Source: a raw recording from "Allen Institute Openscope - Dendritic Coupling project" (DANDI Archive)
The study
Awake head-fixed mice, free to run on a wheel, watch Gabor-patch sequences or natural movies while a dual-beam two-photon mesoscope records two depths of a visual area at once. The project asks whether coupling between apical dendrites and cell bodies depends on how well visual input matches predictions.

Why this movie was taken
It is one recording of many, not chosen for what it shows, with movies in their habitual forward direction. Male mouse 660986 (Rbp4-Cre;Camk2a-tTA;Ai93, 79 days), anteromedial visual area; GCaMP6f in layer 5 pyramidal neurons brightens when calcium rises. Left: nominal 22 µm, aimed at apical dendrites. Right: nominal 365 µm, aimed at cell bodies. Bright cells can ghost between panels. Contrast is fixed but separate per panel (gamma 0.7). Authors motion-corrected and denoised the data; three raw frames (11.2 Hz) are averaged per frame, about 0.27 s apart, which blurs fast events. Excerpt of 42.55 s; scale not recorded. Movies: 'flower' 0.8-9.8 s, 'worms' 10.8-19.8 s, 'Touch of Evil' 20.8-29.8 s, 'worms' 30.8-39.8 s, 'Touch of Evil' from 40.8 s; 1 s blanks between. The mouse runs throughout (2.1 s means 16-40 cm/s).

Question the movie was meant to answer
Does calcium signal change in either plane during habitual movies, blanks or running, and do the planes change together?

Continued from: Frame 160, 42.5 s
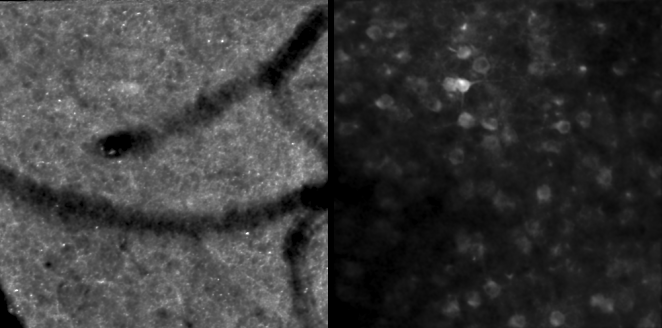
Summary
Layer 5 pyramidal neurons receive input near their somata and on apical tufts near the brain surface, and back-propagating and dendritic spikes can link the two. Here they worked as a sparse, shifting population. At 0.0 s few cells stood out and no tuft branch was lit. From 1.1 s, just after the first movie began, somata fired probable spike bursts in turn, with those at 12.6-12.8 s, 16.6 s and 33.7-34.3 s among the strongest. Tufts lit in separate brief waves (for example 7.2, 15.5, 17.1-17.4, 21.4, 23.3-23.5, 31.3, 33.5 and 37.2 s) and usually faded within about half a second, while somata dimmed more slowly, as reported in other layer 5 neurons [PMC6974354]. Some waves followed movie starts, but others arose mid-movie. Between waves tufts were mostly quiet while some somata stayed bright, as at 19.5-20.9 s and at 42.5 s, when the adjacent pair was still raised.

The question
The movie answers this partly. Calcium clearly changes in both planes during movies (12.8, 21.4 and 33.5 s against the quiet tufts of 0.0 and 42.5 s). One pair cell rose within a second of all five movie starts, so onset is a real drive for some cells. Blanks differed: somata fired in those after flower and both 'worms' showings (10.2, 20.1-20.3, 40.1 s), but the blank after 'Touch of Evil' was almost silent in both planes. Tufts were mostly quiet in blanks, apart from segments that lit with a lower soma at 10.4 s, before movie onset, and branches at 39.9 s just after a movie ended; the blanks last only 1 s. Running's effect cannot be judged, because the mouse never stopped. The planes did change together overall: total activity rose and fell in step (correlation about 0.6 with ghosts left out). Cell by cell the match was partial: both rose at 31.3 and 41.7 s, whereas bursts at 16.6 and 36.1 s had no clear tuft counterpart. No trunk was traced, so same-cell coupling is not shown.

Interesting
1. Part of the activity repeated at the same clip times. In both 'worms' showings three somata fired in the same order at about 2-3 s, the ring-shaped soma rose at 5.3 s, and late cells repeated at 6-9 s; dendrite patterns also recurred, sometimes shifted by about a second, while different clips did not match. This fits tuning to clip content, with some bursts (33.7 s) unrepeated. Confidence is moderate with two showings; test many repeats against shuffled timing.

2. Some somata repeatedly fired with the same branches: a round soma with a branch beside the vessel's blind end (4.0, 7.2, 9.1, 20.1, 39.9 s), and a lower soma with branches over it (10.7, 23.8 s, but only faintly in a weaker burst at 21.4 s). Other strong bursts (12.6, 26.0 s) lacked a visible tuft partner. Tuft invasion may vary with burst strength, since about 40% of somatic events fail to reach the tuft in other recordings [PMC6974354], but tufts may also lie out of view. Trace single cells in a volume stack, then image both compartments faster.

3. A short deep process flared with one branched superficial dendrite all three times that dendrite lit strongly (2.4, 7.0, 17.1 s), once while the nearby ring-shaped soma was silent. It and some compact deep spots (34.0 s) may be dendrites of deeper somata, which would explain tufts without somatic partners. Confidence is low to moderate, since another such spot followed its branch at 13.9-15.8 s but not at 35.6 s; a stack following each up and down would decide.

